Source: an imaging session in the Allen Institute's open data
# In a mouse that sits still, VIP interneurons follow different rules in different visual areas

VIP interneurons are often described as the cortex's arousal switch: the animal starts to run, and they turn on together. This mouse barely ran in 69 minutes, which exposed what else controls them. In primary visual cortex, gratings shut VIP cells down almost completely, while moving dots excited nearly all of them. In a neighbouring area they favoured a whole scene sliding backwards in one piece, and a small odd patch in the moving scene removed more than half of their response. In another, a third of them grew quieter when the mouse moved.

The mouse held a surprise too. Nine times out of ten, when the scene slid forwards, it pushed its wheel by about a millimetre.

## The circuit and the experiment

VIP cells are inhibitory neurons named for the vasoactive intestinal peptide they make. Other work has shown that they inhibit somatostatin (SST) interneurons, which in turn inhibit the excitatory pyramidal cells (Pfeffer et al., 2013). An active VIP cell can therefore release its neighbourhood from inhibition. SST cells inhibit VIP cells in return, so the two types compete. Running recruits VIP cells (Fu et al., 2014), whereas large, high-contrast patterns favour SST cells (Dipoppa et al., 2018; Millman et al., 2020). Only VIP cells were visible here, so every statement below about their partners is an inference.

This Allen Institute OpenScope session followed 156 VIP cells in one adult male mouse, using two-photon imaging of the calcium indicator GCaMP6f. The cells lay 79 to 189 µm deep, in four areas recorded at once: 37 in primary visual cortex (V1), 36 in the lateromedial area (LM), 33 in the posteromedial area (PM) and 50 in the rostrolateral area (RL). Cells that appeared at two depths count once. Activity is given as the percentage change in a cell's fluorescence (ΔF/F).

The head-fixed mouse had no task and no reward. It saw twelve minutes of small gratings at different positions, then two minutes each of full-screen drifting gratings, grey screen and black screen. Fifty minutes of bright moving dots on black followed, in about 2,000 one-second trials with half-second gaps. The dots formed a wide field, a small central patch, or a field with a patch that moved in another direction. Their coherence, the share of dots travelling together, was 0, 60 or 100%. The wheel turned forward faster than 1 cm/s for only 0.7% of the session.

## Gratings and their aftermath

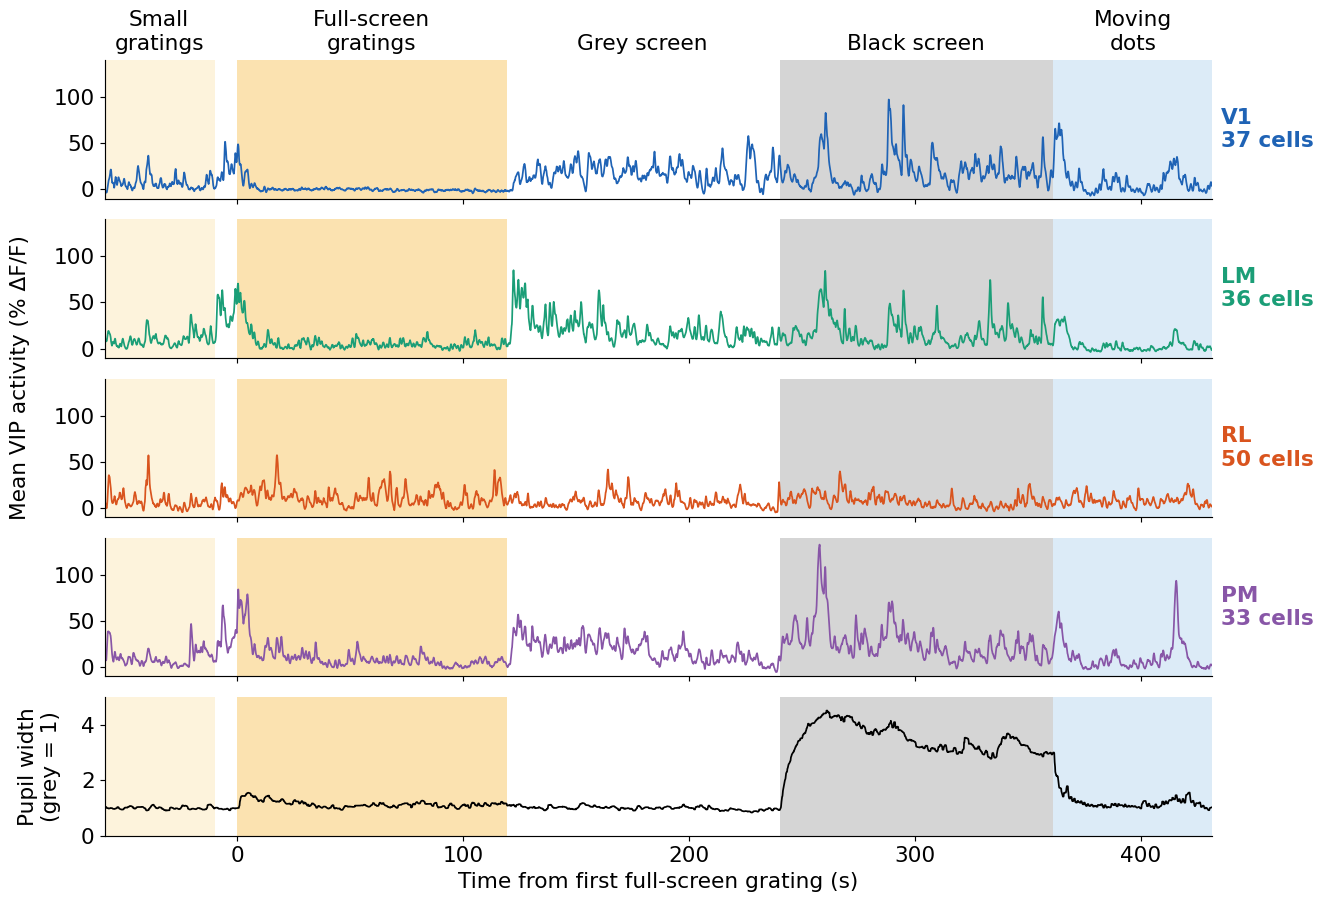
**1. Gratings silence VIP cells in V1, and the silence outlasts the stimulus.** The figure shows each area's mean activity across the changes of stimulus. In front of a blank grey screen, V1 cells were busy, averaging 8.1 calcium transients a minute. Within about ten seconds of the first full-screen grating they had stopped. For the rest of the block they averaged 0.13 a minute, and 32 of the 37 produced no detectable transient at all, against 3 on grey.

The suppression was milder in LM, where the rate was 2.9 a minute against 9.8 on grey, and in PM, where it was 3.5 against 9.3. RL went the other way, with 7.5 against 5.2. Drowsiness is an unlikely explanation, since the pupil was 13% wider during the gratings than on grey and the mouse moved more.

The areas also recovered at different speeds. In the half-second gaps between gratings, 23 of 36 LM cells and 18 of 33 PM cells began to climb, only to be cut off by the next grating. Just 2 V1 cells did so. After the last grating, LM cells returned in 1.6 s, PM cells in 1.8 s and V1 cells in 2.8 s. LM overshot, averaging 55% ΔF/F from two to ten seconds after the end, about four times its level in the last minute of grey. These timings come from a single transition. However, LM also rebounded when the small gratings ended, with the mouse motionless, and largely the same cells led both rebounds (rank correlation 0.63).

Suppression of VIP cells by high-contrast gratings is known (Millman et al., 2020), as is their ramping between familiar images (Garrett et al., 2020). The probable cause is inhibition from SST cells. This session suggests that the inhibition is deeper or longer-lasting in V1, so that a stimulus rhythm which lets LM and PM cells surface in each gap keeps V1 cells continuously off.

## Moving dots

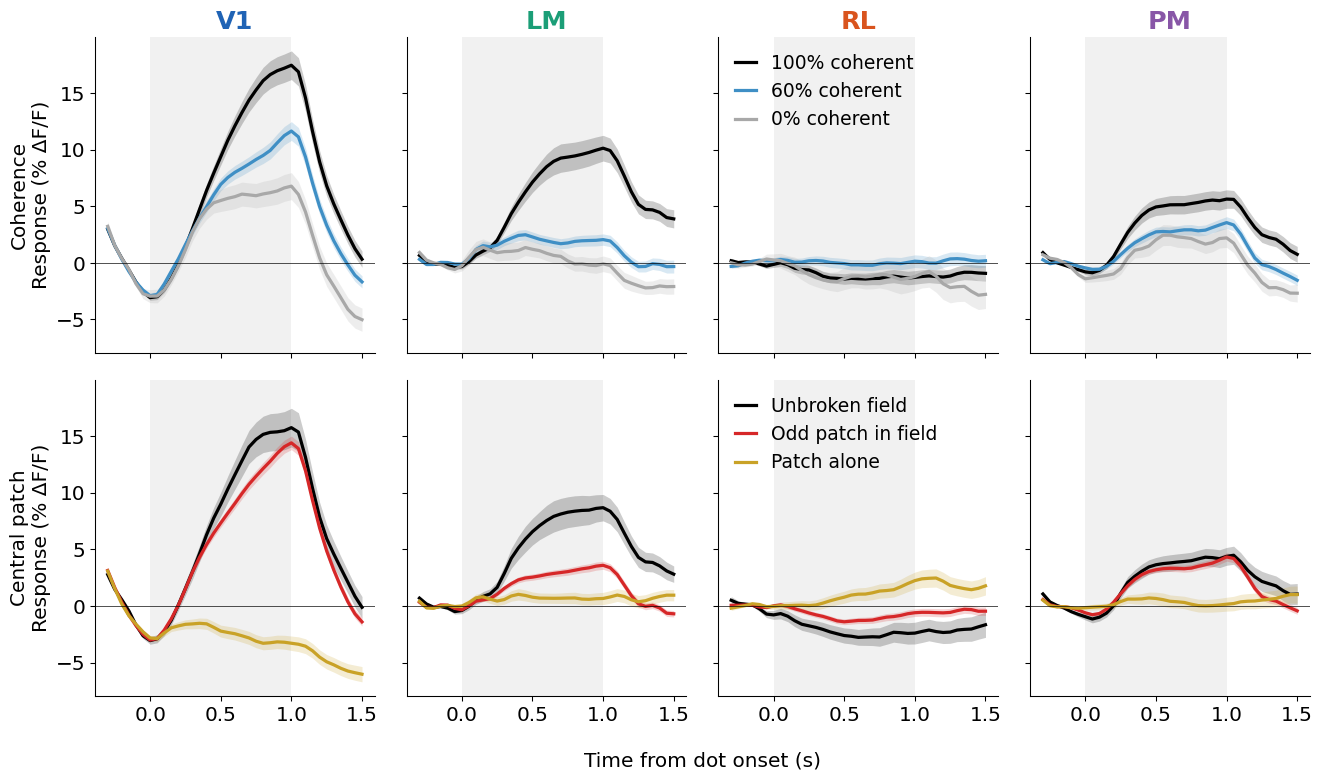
**2. Dots excite the cells that gratings silence, and coherent dots do it best.** The figure shows mean responses with standard errors, and the grey band marks the stimulus. Wide fields of dots excited 35 of 37 cells in V1, 19 of 36 in LM and 17 of 33 in PM. Only 5 of 50 RL cells were excited, and 27 were less active with a wide field than with the patch alone. Unlike the gratings, each field lit up a black screen, so part of this response may be to light.

The V1 response to coherent dots built slowly. It reached half its height at about 0.45 s, was still rising when the dots vanished, and then fell by half within a quarter of a second. That decay, left over from the preceding trial, explains why the V1 curves start on a downward slope.

As coherence rose from 0 to 60 to 100%, the mean V1 response grew from 5.5 to 8.2 to 12.5% ΔF/F, and the PM response from 1.8 to 2.7 to 4.9%. LM was far more demanding, giving 0.4, 2.0 and 8.1%. Scrambling two dots in five thus cost LM three quarters of its response and V1 about a third. Responses grew with coherence in 20 V1 cells, 23 LM cells and 14 PM cells, and in no RL cell. The pupil constricted by about 18% at every coherence, so brightness is unlikely to explain this growth.

In V1 the three curves rise together for roughly the first third of a second and only then separate. A plausible reading is that an early input reports that the screen has lit up, and a later one, from local pyramidal cells or other areas, reports that the dots agree. Dots may also recruit SST cells less well than continuous stripes do. The excitation has a limit, though. V1 fluorescence during dots averaged 13% ΔF/F, against about 18% on the long blank screens, and inferred firing was about equal in the two. The dots bring these cells back from a low level that the stream of stimuli itself seems to impose.

**3. A small odd patch removes most of the LM response.** The central patch was about an eighth as wide as the dot field. Shown alone, it barely affected LM cells (0.7% ΔF/F). Yet when it was set into a fully coherent field and moved in a different direction, the LM response fell from 7.2 to 2.8%. That is a loss of 61%, with a 95% confidence interval of 43 to 71%, based on 88 unbroken and 614 broken fields moving in the same four directions. The losses in V1 (16%) and PM (11%) were indistinguishable from chance, though the three sites were most sensitive to different parts of the screen.

Of the 36 LM cells, 33 shifted this way, 7 of them reliably on their own. The loss appeared at both depths and in both halves of the session, and it survived allowance for pupil size, eye movement and wheel movement. It was not universal. It was smaller on trials with a motionless wheel (5.8 to 3.5%) and nearly absent for downward motion. At 60% coherence LM had little response to lose, and V1 showed a marginal drop of 22%.

The size of the disagreement did not matter. Patches moving 45°, 90°, 135° or 180° away from the field all left LM responses between 2.6 and 3.0%. Over this range, the cells gave no sign of measuring how much two motions conflict. They acted more like detectors of unbroken flow, which both scattered noise and a local flaw can spoil.

One guess is that the patch's border excites other neurons that inhibit VIP cells. Another is that the patch interrupts an input that needs continuous motion across a long stretch of the scene. The patch never moved with the field, so the session cannot tell whether the different motion or simply the border is responsible.

## Direction matters to the cells and to the body

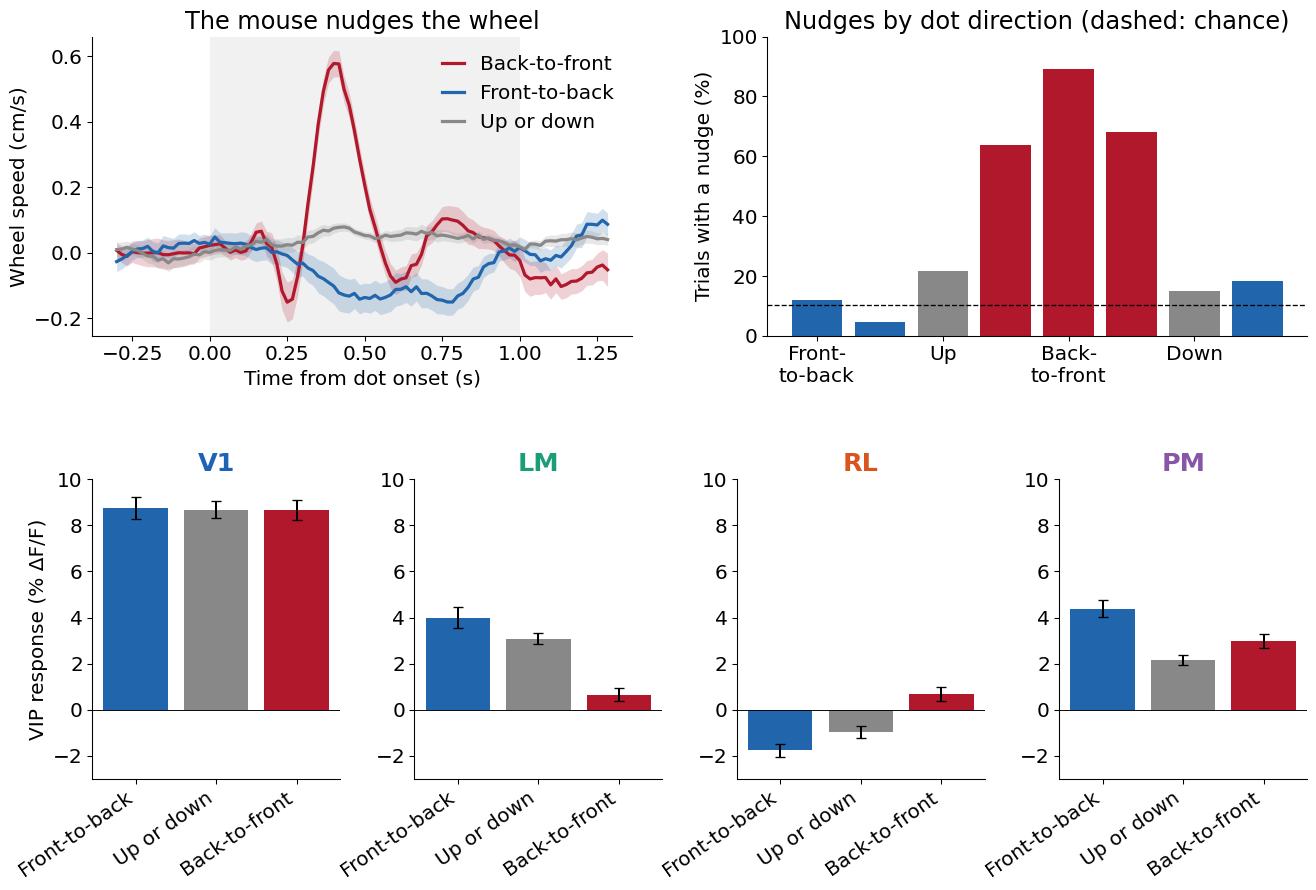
**4. Back-to-front motion triggers a tiny, reliable push.** Directions here assume the usual convention for this apparatus, in which front-to-back is what the eye sees during forward walking. When a fully coherent field moved back-to-front, the mouse nudged the wheel forward on 156 of 175 trials (89%). It did so on 12% of front-to-back trials, close to the 10% expected by chance.

The movement began with a slight backward flick about 0.2 s after the dots appeared, peaked at 0.4 s and advanced the wheel by 0.8 mm on average. Front-to-back motion produced a slower, weaker movement in the opposite direction. The nudge did not habituate over fifty minutes. It occurred on 75% of back-to-front trials at 60% coherence, and the central patch alone did not evoke it. Gratings did, on 17 of 30 trials with a back-to-front component against 2 of the other 50.

This looks like a postural reflex. A world sliding forward implies that the body is slipping backward, and a forward push would correct that. It could also be a flinch, since the mouse's other twitches had a similar back-then-forward shape. The pathway is unknown and need not involve cortex. Even in this passive animal, different directions of motion came with different actions.

**5. LM and RL lean in opposite directions.** The lower panels pool all wide-field trials at 60 and 100% coherence, most of which contained a patch, and group each horizontal direction with its two neighbouring diagonals. LM cells responded with 4.0% ΔF/F to front-to-back motion and 0.7% to the reverse (8.0 and 2.8% for unbroken fields). Thirty of them reliably preferred front-to-back, and only one the opposite. LM cells thus responded least to the motion that made the mouse move. PM leaned the same way (4.4 against 3.0%), though only in the second half of the session.

V1 had no net bias (8.8 against 8.7%), even though 24 of its 37 cells distinguished among the eight directions. V1 VIP cells are known to prefer front-to-back motion, but for faint gratings and mainly during running (Millman et al., 2020). With bright dots and a still mouse, the bias showed in LM instead. It may depend on stimulus and state as much as on fixed wiring.

RL activity fell by 1.8% with front-to-back motion and rose by 0.7% with back-to-front. Twenty RL cells favoured back-to-front and 13 the reverse. The nudge is the obvious suspect, but on trials with little wheel movement the RL difference remained (−1.1 against 2.6%), as did the LM difference (3.3 against 0.0%). On the other hand, the back-to-front preference in RL was strongest in cells that were also excited by fidgeting. LM's bias is probably mostly visual. RL's could reflect bracing, whisking or arousal that never reached the wheel.

## Movement and shared activity

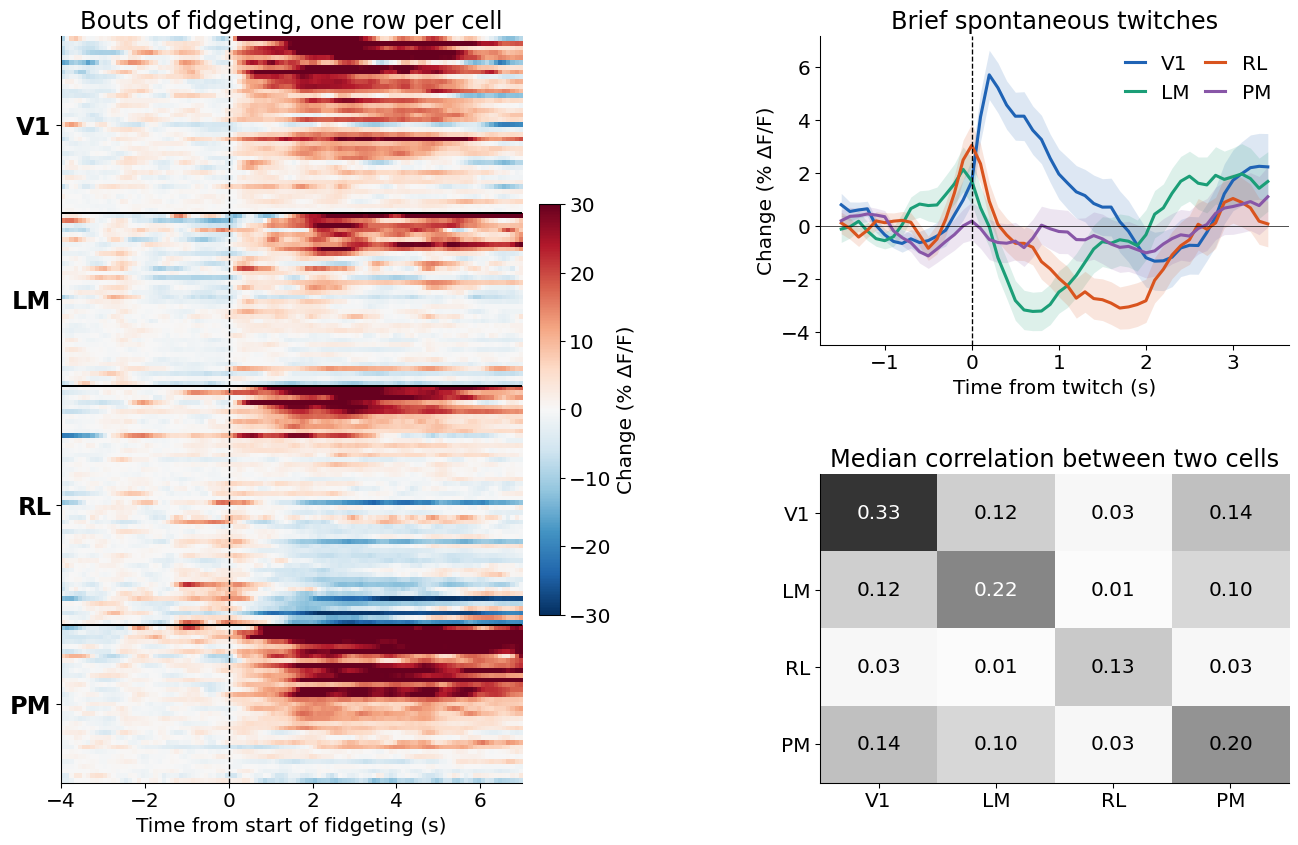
**6. Fidgeting recruits V1 and PM but pushes RL cells both ways.** The mouse made 57 well-separated bouts of shuffling on the wheel, typically lasting 3 s and peaking at only 2.5 cm/s. These excited 32 of 37 cells in V1, 26 of 33 in PM and a third to a half of those in LM, with mean rises of 14, 13 and 6% ΔF/F. Only two cells in those three areas were suppressed. Many bouts began during back-to-front dots, but the pattern survived allowance for the stimulus. Sustained running is evidently not needed for the classic VIP response.

In RL, about a quarter of the cells were excited, by roughly 10%, and a third were suppressed, by 9%, with the rest spread between them. The area's mean hardly changed. Cells kept their habits from one half of the bouts to the other (correlation 0.81), and the left panel shows one half, ordered by the other. The suppressed cells did not dim when they were already quiet, which argues against the brain simply shifting out of focus. The excited RL cells fluctuated with the V1 population (median correlation 0.20), while the suppressed ones did not (0.00).

Briefer movements separated even V1 from LM. Before the dots began, the mouse made 161 isolated twitches of about a quarter of a second. In the following second, V1 activity rose by about 3% while LM activity fell by 2.5%, and PM did not change. RL rose briefly, then fell by 3%. The contrast between V1 and LM depended on context: the V1 rise was clear only during the small gratings, and both changes were much weaker during the dots.

The widespread excitation probably reflects the cholinergic input known to reach VIP cells during locomotion (Fu et al., 2014). The decreases need a second influence. Movement might drive local inhibition that outweighs the excitation in some cells, or the excited and suppressed RL cells might be different VIP subtypes.

**7. VIP cells are active in brief episodes, shared mainly within their own area.** The median cell produced five detectable transients a minute, and the middle 80% of cells ranged from 0.8 to 11. A typical transient reached about 40% ΔF/F and lasted 0.8 s at half height, and probably reflects a burst of spikes. The busiest tenth of a typical cell's seconds held two thirds of its inferred firing.

Beyond their average responses to the dots, two V1 cells fluctuated together with a median correlation of 0.33. The figure was 0.22 within LM, 0.20 within PM and 0.13 within RL. Pairs that spanned V1, LM and PM reached 0.10 to 0.14, but pairs linking RL to any other area reached only 0.01 to 0.03. The pattern held on blank screens, away from bouts of movement, and after stricter removal of the glow from surrounding tissue. It suggests that each area's VIP cells pool input from their own neighbourhood, on top of a weaker common signal that most of these RL cells share little of.

RL's independence needs care. About half the cells in V1 (17), LM (20) and PM (19) were clearly sensitive to where a small grating appeared, whereas RL had only a few weakly sensitive cells. Part of RL also maps the whiskers (Matsumoto et al., 2025). The imaged region may have been concerned mainly with touch, or with space beyond the edge of the screen, and another part of RL might behave more like its neighbours.

## What this suggests about the circuit

In this mouse, one class of interneuron carried at least three different signals at the same moment. V1 cells acted largely as a group, switched off by gratings and on by dots or movement. LM cells favoured coherent, unbroken, front-to-back flow, and PM cells resembled a milder mixture of the two. RL cells divided over the animal's own movements.

If these cells release pyramidal neurons from inhibition as they do elsewhere, each area opens that gate under its own conditions. For LM, the best condition resembles the view during forward travel, and a small object moving on its own partly closes the gate. That interpretation is a guess. With one mouse and one imaged site per area, differences between areas could also reflect depth or the part of the visual field that each site represents. The session does establish that knowing this animal's arousal was not enough to say what its VIP cells were doing.

